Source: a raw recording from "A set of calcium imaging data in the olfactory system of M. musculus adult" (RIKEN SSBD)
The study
Two-photon GCaMP imaging in living adult mice at several stages of the olfactory system (sensory neurons, their axon terminals, mitral/tufted cells), comparing activity during different nasal airflows and odors at several dilutions.

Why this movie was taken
It is one trial of a series pairing two odors with periodic or continuous nasal airflow; it was not chosen for what it shows. It films mitral/tufted cells of the olfactory bulb (dendrites in glomeruli, inferred). GCaMP variant and mouse genotype are not recorded. Both panels show the same 509 x 24 µm strip. Top: fluorescence (gray), lightly smoothed. Bottom: dF/F against the mean of 47-52 s, blurred by 4 µm: black no change, red +30%, yellow +80%, white +150% or more, blue -25%, cyan -50%. 207 frames, 0.106 s apart, each the mean of 3 scans, from 47.0 to 68.8 s of a 76 s recording. Stimulus times are not recorded; odor onset near 54 s is inferred from other sampled trials, and the odor may be pulsed. Motion, bleaching and detector offset are not corrected.

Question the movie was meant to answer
Does fluorescence in the strip change around odor delivery under continuous airflow, and if so where, when and in which direction?

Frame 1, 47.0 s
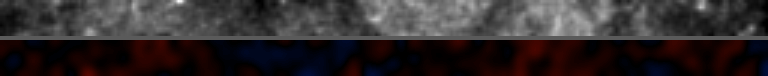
Mitral and tufted cells, the output neurons of the olfactory bulb, are being filmed here through GCaMP, which brightens as calcium rises. The strip probably crosses their apical tufts within several glomeruli: two brighter patches of textured neuropil, each roughly 70 µm across, are about glomerulus-sized, and the darker gaps between them could be borders or sparsely labelled tissue.

In the mouse bulb generally, sensory axons expressing the same odorant receptor converge on a glomerulus and release glutamate onto these tufts. Spikes and synaptic input then raise dendritic calcium, while periglomerular and granule cells provide inhibition. An odor can therefore excite some glomerular outputs and suppress others. Airflow matters because it sets how odor reaches the epithelium, and sensory neurons can also respond to airflow pressure itself. Continuous flow should weaken the sniff-like rhythm of input, so valeraldehyde tests how these outputs respond without strong pulsing.

The cells now appear to be at rest, about 7 s before the inferred odor onset. Calcium signals lie close to baseline, with only faint rises over parts of the neuropil and a slight dip in a dimmer stretch between them. Such small deviations could be spontaneous activity, but noise or slight tissue movement would look the same in one frame.

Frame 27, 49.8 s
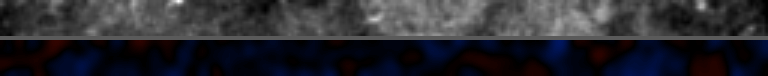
The mitral and tufted cells stay in their resting state, still about 4 s before the inferred odor onset, but the brightest patch is not quiet. Calcium across nearly its full width rises about 8-10% at 47.3, 47.7-47.9 and 49.4 s, each time for 0.1-0.3 s, and slips 3-5% low at 48.2 and 48.9 s. Its two halves move together, its fluctuations are almost three times those of the dimmer territories, and the tissue holds its position, so noise and movement explain them poorly.

Tufts sharing a glomerulus receive common input and are known to be coupled, so shared spontaneous activity probably drives these rises. The neighbouring bright patch rises only about 3% at 48.1-48.4 s, out of step and barely beyond its own scatter. By 49.8 s every territory is near baseline, and the mild dips are not evidence of inhibition. The patches keep their brightness throughout, so their contrast probably reflects dendrite density and GCaMP level more than ongoing firing.

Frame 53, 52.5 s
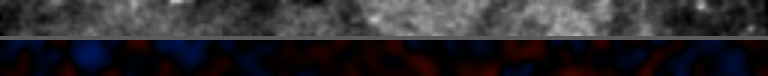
The mitral and tufted cells remain in their resting state, with no sustained response about 1.5 s before the inferred odor onset. The brightest patch keeps fluctuating as a unit: calcium falls about 6% across its width at 50.0-50.1 s, again by 6-7% at 51.2-51.7 s, returns just above baseline at 51.9-52.0 s, dips about 5% at 52.1-52.4 s and is back just above baseline by 52.5 s. The neighbouring patch does not follow it, and is if anything slightly raised at 51.6 s.

That independence supports reading the patches as separate glomeruli, whose tufts share input within a glomerulus but not across the border. Because baseline is itself an average over ongoing activity, the dips are probably lulls in spontaneous firing or receptor input rather than active inhibition. They have no fixed period, and no territory pulses in step with a sniff, as expected if continuous airflow gives the receptor neurons no rhythmic drive; in rats, constant nasal flow likewise failed to impose a slow bulb rhythm (PMC3027679). Changes of this size belong to the pre-odor background.

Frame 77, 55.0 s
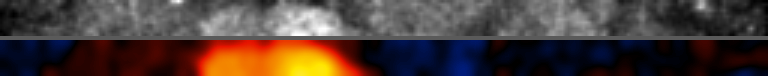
The mitral and tufted cells of one territory have abruptly become active, probably as valeraldehyde input reaches their glomeruli. Calcium there is still at baseline one step earlier, at 54.9 s, but by 55.0 s dF/F averages about +50%, and up to +75% or more locally, across about 100 µm of neuropil. So fast and widespread a rise suggests synchronous receptor-axon glutamate release driving many tufts at once, with spikes and dendritic calcium entry adding to it. Tissue movement cannot explain it, because neighbouring structures hold their positions.

The active zone has two rounded lobes, each about 50 µm across, separated by a faint darker seam and stronger on the side nearer the brightest resting patch. They could be two glomeruli or parts of one. This stretch was dim at rest, so resting brightness does not predict which tufts the odor recruits.

The adjacent brightest patch is about 6% low, but it was already 8% low at 54.8 s, before the zone fired, and dipped about 7% at 52.9-53.0 s. Lateral inhibition from the zone is therefore not shown.

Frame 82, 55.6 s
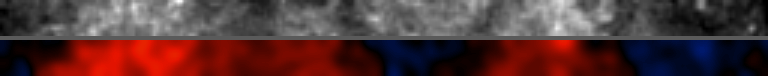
The mitral and tufted cells respond as a staggered sequence of glomerular territories. Tufts in the first zone peak at 55.1 s and then subside. A second territory, on the far side of that zone from the brightest resting patch, joins at 55.1 s and averages just above +100% over about 85 µm at 55.3-55.4 s, falling to about +25% by 55.6 s. Different receptor sensitivities to valeraldehyde probably set this order, with local inhibition shaping it too; mitral and tufted cells are known to vary widely in response latency even to one inhalation (PMC6597857). The quick decay means the drive was brief, as from an odor pulse, a residual breathing cycle or feedback inhibition.

The patch beyond the brightest one climbs more slowly, to about +14% at 55.6 s, and could be a weaker or later responder.

The brightest patch stays about 10% low across its width while its neighbours are most active, then nearly recovers by 55.6 s. The dip began before the first zone fired, so that zone did not start it; lateral inhibition may have prolonged it, but similar pre-odor dips mean one cycle cannot prove this.

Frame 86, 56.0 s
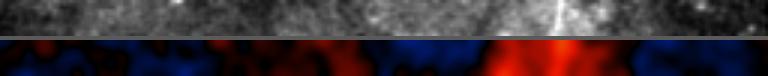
The mitral and tufted cells of the first zone fire a second, much weaker burst while the second territory shuts down. Tufts in the first zone climb again to about +25% at 55.8 s, roughly 0.6 s after their first peak and less than half as strong, and are near baseline by 56.0 s. The second territory drops from about +25% to baseline within 0.2-0.3 s. Repeated brief bursts suggest rhythmic drive despite the nominally continuous airflow, perhaps from residual breathing or odor pulses; two cycles cannot separate these from bulb-generated rhythm. The weak second burst could reflect depressed receptor release or feedback inhibition after the first.

The patch beyond the brightest one sags at 55.7 s, then reaches about +20-25% by 55.9-56.0 s, so it is a later, fluctuating responder rather than a simple slow climber. A thin process crossing it brightens most, to about +30%, probably a dendrite carrying calcium from spikes.

The brightest patch rises just above baseline at 55.7 s, then dips about 10% across its width at 55.9 s. The repeat makes a response-locked dip more likely, through lateral inhibition or reduced receptor input, but pre-odor dips were nearly as deep.

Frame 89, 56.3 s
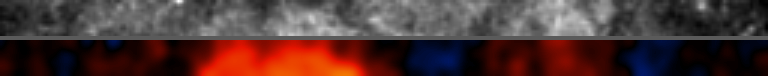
The mitral and tufted cells of the first zone fire a third synchronous burst, stronger than the second but only a little over half the first. Their calcium sits slightly below baseline at 56.1-56.2 s, then jumps to about +30-35%, up to about +45% locally, across roughly 100 µm within one 0.1 s step. Both lobes rise together, suggesting a shared input, or two parts of one glomerulus. With bursts starting about 0.6-0.7 s apart, recurring drive now looks more likely than a single odor volley, though breathing, odor pulses and bulb rhythm remain possible sources.

The second territory is still near baseline; it also lagged in the first cycle. The patch beyond the brightest one decays from about +23% to +10%, and the thin process fades with it, so these tufts are active out of step with the first zone.

The brightest patch recovers from about 5% low to near baseline as the first zone fires. This weakens immediate inhibition from that zone as the cause of its dip; delayed inhibition or falling receptor input could still explain it.

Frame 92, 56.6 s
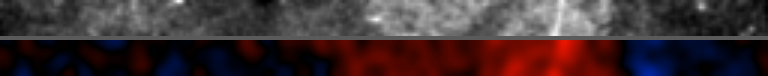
The mitral and tufted cells hand activity across the strip: the first zone shuts off as the patch on the far side of the brightest one becomes more active. First-zone calcium falls from about +30-35% to +10% by 56.5 s and is near baseline by 56.6 s, so this burst is as short as the earlier ones. Input probably ends quickly, with feedback inhibition perhaps helping.

That late patch climbs again to about +17%, its thin process to about +23%. It therefore rises as the first zone falls for a second time, which supports a consistent lag between glomeruli. The brightest patch, recently low, rises to about +9% across its width. Rebound or late excitation could do this, but it rose as far on its own before the odor. The tissue barely shifts and its texture is unchanged, so movement is unlikely to explain these rises.

The second territory stays near baseline, so this cycle fails to recruit it. Dim tissue past the late patch holds a weak dip of about 4%, too small on its own to call inhibition.

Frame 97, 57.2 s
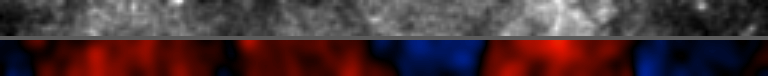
The mitral and tufted cells of the first zone fire a fourth burst, and the second territory joins weakly after missing the previous cycle. First-zone calcium is about 5% below baseline at 56.7 s, reaches about +35-40% across roughly 100 µm at 56.9 s, and falls to below +10% by 57.2 s. The bursts now start about 0.6 s apart, the period of one artificial sniff in this series' periodic-airflow trials. That match favours odor arriving in timed pulses, though breathing or the bulb itself could still pace them.

The second territory waits until 57.2 s, then rises to about +14%. Its lag of about 0.2 s matches the first cycle, but the rise is several times weaker, probably because receptor input is later and nearer threshold.

The late patch never fully settles, staying near +13-18% and climbing again by 57.2 s, so its tufts carry a sustained response with ripples.

The brightest patch loses its rise and falls about 6% below baseline. Delayed inhibition fits, but its rise after the third burst shows this is not a fixed consequence of first-zone firing.

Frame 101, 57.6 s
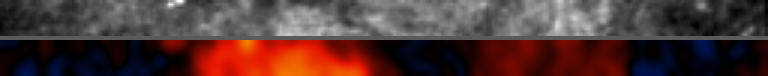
The mitral and tufted cells of the first zone fire a fifth burst, about 0.6 s after the fourth, so the rhythm now holds across five cycles. First-zone calcium falls about 6% below baseline by 57.4 s, then climbs to roughly +20% at 57.5 s and +30-40% at 57.6 s. The preceding trough suggests that receptor input lapses between bursts, perhaps with feedback inhibition as well. The second territory returns to baseline by 57.4 s and has not rejoined.

The late patch peaks near +20% at 57.3 s, in the first zone's trough, and is down to about +11% by 57.6 s. This repeated lag fits a fixed phase for each glomerulus within one shared cycle. Its thin process stays near +32% at 57.4 s while the surrounding tufts fade, probably because it belongs to a more active cell.

The brightest patch dips about 8% at 57.3 s, then rises about 9% just before the first zone peaks. The dip therefore recurs mainly between bursts, which fits delayed inhibition or a lull in its own input.

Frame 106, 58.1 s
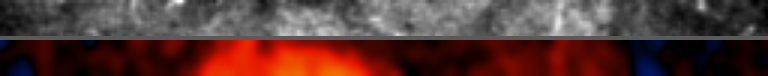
The mitral and tufted cells of the first zone complete another cycle and fire a sixth burst, again about 0.6 s after the fifth. Their calcium is near baseline by 57.8 s and about 5% below it at 57.9-58.0 s, then jumps to roughly +30-35% by 58.1 s. So steady a period suggests an external clock, such as timed odor pulses, better than free breathing, although respiration is not recorded. A small spot at the zone's edge decays more slowly, perhaps one cell or dendrite with longer-lasting calcium. The second territory again does not join.

The late patch peaks at about +20% near 57.9 s, in the first zone's trough, and its thin process reaches about +30% with it.

The brightest patch swings both ways: it dips about 6% as the first zone shuts off, then rises to about +11% by 58.0 s. Suppression followed by rebound or late input fits, since it keeps time with the bursts.

The tissue bordering the late patch is weakly low, by 2-5%, between bursts. Phasic suppression is possible, but a deficit this small could have other causes.

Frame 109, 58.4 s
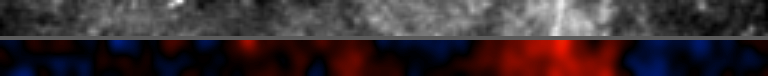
The mitral and tufted cells again pass activity from the first zone to the late patch, so this alternation is now a repeated feature of the response. First-zone calcium holds near +30% at 58.2 s, drops to about +15% one step later and is near baseline by 58.4 s. Halving within about 0.1 s is fast even for a quick GCaMP, so firing probably stops abruptly. The small spot at its edge again outlasts the rest, favouring a distinct cell or dendrite over noise.

The late patch climbs smoothly from about +10% to +17%, its process to about +24%, probably following its own later receptor input.

The brightest patch, lying between them, slips only about 5% below baseline at 58.3 s and is back by 58.4 s. That falls within its pre-odor wobble, so this cycle alone says little about lateral inhibition; its neighbours' opposite changes do argue against a uniform focus shift. The second territory stays silent.

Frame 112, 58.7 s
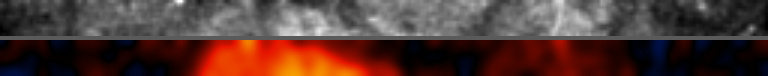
The mitral and tufted cells of the first zone fire a seventh burst, about 0.6 s after the sixth. Their calcium slips roughly 5% below baseline at 58.5 s, returns to it by 58.6 s, then jumps to about +35-40% within one step. Both lobes rise together, with the one nearer the brightest patch slightly stronger, as in the first burst. After the large first burst and the weak second, the later ones stay level at about 33-39%, so receptor adaptation or synaptic depression seems to settle early rather than wear the drive down. The second territory still does not join.

The late patch fades from about +17% to +10% as the first zone ignites, keeping its opposite phase, and its thin process fades too.

The brightest patch rises about 10% at 58.6 s, just before the burst, and loses most of that rise during it. This timing again fits inhibition from the neighbouring zone or its own rhythmic input. The tissue bordering the late patch returns to baseline, which argues against bleaching or steady drift as the cause of its weak dips.

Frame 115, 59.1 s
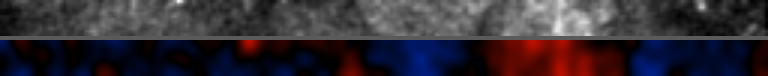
The mitral and tufted cells of the first zone end their seventh burst, and activity passes to the late patch again. First-zone calcium falls in steps from about +40% to +25%, then +10%, and is at baseline by 59.1 s, as expected when firing stops and calcium clears from the tufts. The small edge spot again outlasts its surroundings, still at about +26% at 59.0 s and +16% at 59.1 s, consistent with a distinct cell or dendrite. The second territory stays silent.

The late patch builds gradually from about +9% to +14%, its thin process slightly higher, still out of step with the first zone.

The brightest patch starts dipping while the first zone is active and is about 6% below baseline once that activity ends. Outlasting inhibition or a lull in receptor input could do this. The tissue bordering the late patch slips about 5% low again, so its small deficit waxes and wanes with the cycle, making phasic suppression more plausible than bleaching or steady drift.

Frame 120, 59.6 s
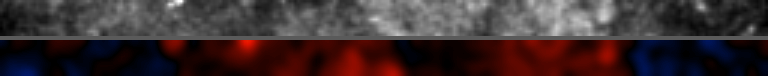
The mitral and tufted cells of the first zone fire an eighth burst, about 0.6 s after the seventh and as strong as any since the first, so their rhythmic drive is not fading. First-zone calcium dips about 6% at 59.2 s, rises to about +20% by 59.3 s, peaks at roughly +40% at 59.4 s and is below +10% by 59.6 s. Its two lobes climb together, while the narrow rim beside the brightest patch is a little ahead of them, perhaps because the tufts there receive slightly earlier input. The edge spot again outlasts its surroundings. The second territory does not join beyond a faint, one-step rise.

The late patch ebbs from about +14% to +7% during the burst, then begins to recover, keeping its opposite phase on a sustained response.

The brightest patch dips only about 5% and is just above baseline by 59.6 s. So strong a burst followed by so shallow a dip weakens simple inhibition from the first zone, leaving its own input rhythm a serious alternative.

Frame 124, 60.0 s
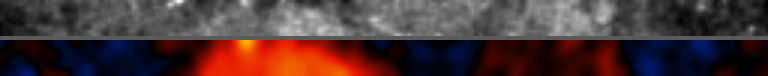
The mitral and tufted cells of the first zone fire a ninth burst, 0.6 s after the eighth. Their calcium lies about 3-5% below baseline at 59.7-59.8 s, jumps to about +35% within one step and is still there at 60.0 s. Since the second burst the period has stayed at 0.60-0.61 s, varying by only about 10-20 ms. Breathing is rarely so exact, and 0.6 s is the artificial-sniff period of this series' periodic trials, so timed odor pulses are now the likeliest source; a rhythm made within the bulb is less likely.

The edge spot nearly fades by 59.8 s, then reaches about +60% at 60.0 s, later and higher than surrounding tufts. A distinct cell or dendrite with later or longer firing fits this well.

The late patch peaks at about +10% in the first zone's trough and ebbs to +6% during the burst, weaker than earlier cycles. The brightest patch rises about 5% just before the burst and returns to baseline during it, too little to separate inhibition from its own input rhythm. The second territory stays silent.

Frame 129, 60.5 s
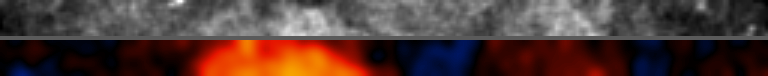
The mitral and tufted cells of the first zone switch off and fire a tenth burst, still without fading nearly 6 s into the response. Their calcium falls to about +18% at 60.1 s, nears baseline at 60.2 s and is 1-4% low at 60.3 s. The narrow rim beside the brightest patch leads at 60.4 s, at about +16%, before both lobes reach roughly +40-45% at 60.5 s. As in the eighth burst, this rim starts first, probably through earlier receptor input. The edge spot again decays more slowly than its surroundings.

The late patch and its thin process rise slightly in the trough, to about +11% and +20%, and ebb with the new burst.

The brightest patch dips about 6-7% across its width after the ninth burst, recovers by 60.4 s, then slips again as the tenth begins, mainly in its far half. The quick return would suit short-delay inhibition but does not exclude its own input rhythm; stray light from the active zone could mask the near half. The second territory shows only a faint, one-step rise of about 8%.

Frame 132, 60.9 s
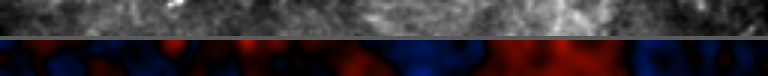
The mitral and tufted cells of the first zone end their tenth burst, and their calcium clears while the late patch stays moderately active. First-zone calcium falls in steps from about +43% to +32%, then +14%, and is near baseline by 60.9 s, as expected if firing stops and calcium clears over a few tenths of a second. The edge spot again outlasts its surroundings, holding near +35% at 60.8 s. The second territory stays silent.

The late patch edges up only from about +9% to +11%; its ripple is now smaller than in the first cycles, so its drive may be adapting.

The brightest patch's dip spreads from its far half across its full width by 60.7 s, about 10% low, while the first zone is still strongly active, and is half gone by 60.9 s. The sharp boundary between the two makes stray light less likely to have hidden much of the near half's dip, so suppression may simply reach that half later. The tissue bordering the late patch stays about 3% low. Shared phasic inhibition or a common lull in receptor input could produce both dips.

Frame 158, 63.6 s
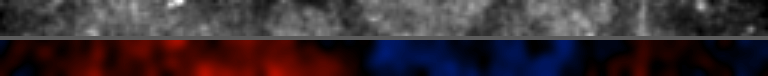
The mitral and tufted cells of the first zone stop bursting just when an eleventh burst is due, at about 61.1 s, and enter their deepest trough so far, probably because the odor pulses have ended, though offset is not recorded. Calcium in both lobes is lowest at 61.5 s, about 11-14% below baseline on average and 20% or more in places. Lingering inhibition, depressed receptor release and a post-burst pause are all plausible, and the dip implies some ongoing activity at rest.

Other territories rise meanwhile, which rules out a uniform focus shift: the brightest patch reaches about +15% at 61.2 and 61.5 s, its largest rises so far, the second territory holds near +8%, and the tissue bordering the late patch returns to baseline. Release from odor-driven inhibition could explain this.

The first zone recovers by 62.0 s, then holds about +10-15% to 63.6 s. Rebound or lingering odor could sustain it. The late patch loses its response by 61.8 s and stays at or slightly below baseline. The brightest patch dips about 6% at 63.6 s without a first-zone burst, so that zone is not required for such dips.

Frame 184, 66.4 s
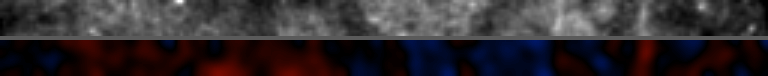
The mitral and tufted cells settle into a weak after-response, with no first-zone burst at any time. First-zone calcium eases from about +10-12% to about +5%, and the second territory stays near +4-9%. Lingering odor, slowly declining receptor input or residual dendritic calcium could sustain this. Its slow decay over several seconds contrasts with calcium clearing within tenths of a second during bursts, so leftover calcium alone is unlikely; slow focus drift remains possible.

The late patch, excited during the odor, now spends this period slightly below baseline, lowest at about 7% at 65.4 s. Receptor adaptation, a pause in firing or lingering inhibition could explain the reversal. The brightest patch dips about 9% at 64.7 s, is slightly raised at 65.3-65.4 s, then falls about 8% across its width by 65.7-65.9 s and mostly recovers by 66.4 s. It has returned to irregular fluctuations with no 0.6 s rhythm, like those before the odor. Its movements relative to the late patch support independent glomeruli and argue against one uniform focus shift. A thin process beyond the late patch brightens by about 15% at 63.8 and 66.3 s, so it may have its own activity, or local movement may contribute.

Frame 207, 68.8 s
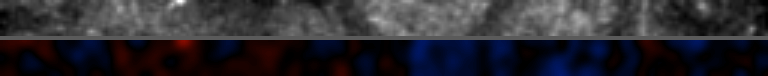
The mitral and tufted cells drift back toward rest, and the excitatory after-response nearly ends while one territory stays slightly low. First-zone calcium declines unevenly from about +5% to near baseline by 68.8 s, with the second territory's faint rise fading alongside it. No burst is seen, as expected if valeraldehyde input has gone, although offset is unrecorded.

The late patch stays about 2-8% low throughout, outlasting its odor excitation by several seconds. Adapted receptor input, reduced firing or lingering inhibition could sustain this, though bleaching or slow drift could contribute to so small a deficit. The brightest patch rises about 5% at 66.9 s, falls about 8-13% across its width at 67.6-68.4 s, and rises again to about +5% at 68.6 s. Those reversals rule out bleaching alone for that patch. Its dip comes without a first-zone burst and is the deepest of the recording, so that zone is not needed to produce one. Both patches are low together here, so shared inhibition, a common lull in input or slight local focus drift remain possible.

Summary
Mitral and tufted cells relay odor input from the bulb's glomeruli, and here their GCaMP signal probably comes from apical tufts. They rested from 47.0 to 54.9 s, with small patch-wide fluctuations mainly in the brightest patch and no sniff-like rhythm. At 55.0 s tufts in one zone about 100 µm wide, dim at rest, rose by about 50-60%. They fired ten synchronous bursts by 60.5 s, 0.6 s apart: the first largest, the second weakest, the rest level at about +33-43%. A second territory passed +100% at 55.3-55.4 s, returned at about +14% at 57.2 s, then stayed nearly silent. A later patch carried a weaker, slowly declining response (about +10-20%) that peaked in the first zone's troughs. The brightest patch, lying between them, swung by about 5-10% either way.

Glutamate from receptor axons probably drove the bursts, with inhibition or lapses in input shaping the dips. When bursting stopped the first zone fell about 11-14% below baseline (61.5 s) while the brightest patch rose about 15%; the zone then held a weak after-response that nearly ended by 68.8 s. The late patch was slightly low after 62 s.

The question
Yes, fluorescence changes near the inferred odor onset, and differently in each territory. It rises in the first zone from 55.0 s (also 58.1 and 60.0 s), briefly in the second territory (55.3-55.4 s), and in the late patch (56.0 s). The clearest fall is in the first zone at 61.5 s. Falls in the brightest patch (about 10% at 55.2, 55.9 and 60.7 s) are less secure: similar ones of 6-8% occur before odor, and deeper ones at 68 s. No burst follows 60.5 s.

Other trials of this strip help. Under periodic airflow, the first zone, second territory and late patch already pulse every 0.6 s before odor, which none does here, so continuous flow removes the resting rhythm. Benzaldehyde under continuous flow drives the second territory, brightest patch and late patch strongly and suppresses the first zone after one brief burst, so the pattern depends on odor and not on flow alone. Stimulus times, odor and flow are still inferred from labels, these are single trials, and no odorless blank was examined.

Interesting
1. First-zone tufts burst every 0.60-0.61 s with a jitter of about 10 ms, despite continuous airflow. Both benzaldehyde continuous-flow trials show ten bursts at the same period, which is also the artificial-sniff period of the series, and no territory shows it before or after. Pulsed odor delivery is therefore likelier than breathing or a bulb rhythm. I am confident of the rhythm, fairly confident of an external clock. Recording odor-valve timing and respiration would settle it.

2. The first zone and late patch alternate. The brightest patch between them follows the same 0.6 s cycle weakly, rising just before each burst and dipping 0.1-0.2 s after it, far more regularly than at rest. Each glomerulus may have its own input phase, or inhibition may pass between them. The alternation is secure; lateral inhibition is uncertain, because dips also occur without bursts and the first one began before the zone fired. Dual-color imaging of axons and tufts, with local GABA-receptor block, would test it.

3. The second territory responds most strongly in the first cycle, then almost drops out while the first zone keeps bursting. It does the same in the one periodic-airflow valeraldehyde trial examined, yet follows all ten benzaldehyde cycles, so its tufts can keep up and the drop-out seems specific to valeraldehyde. Adaptation of its receptors to this odor or growing inhibition could explain this, which is a guess. Repeated trials across dilutions, with axon imaging, would show whether input itself fades.

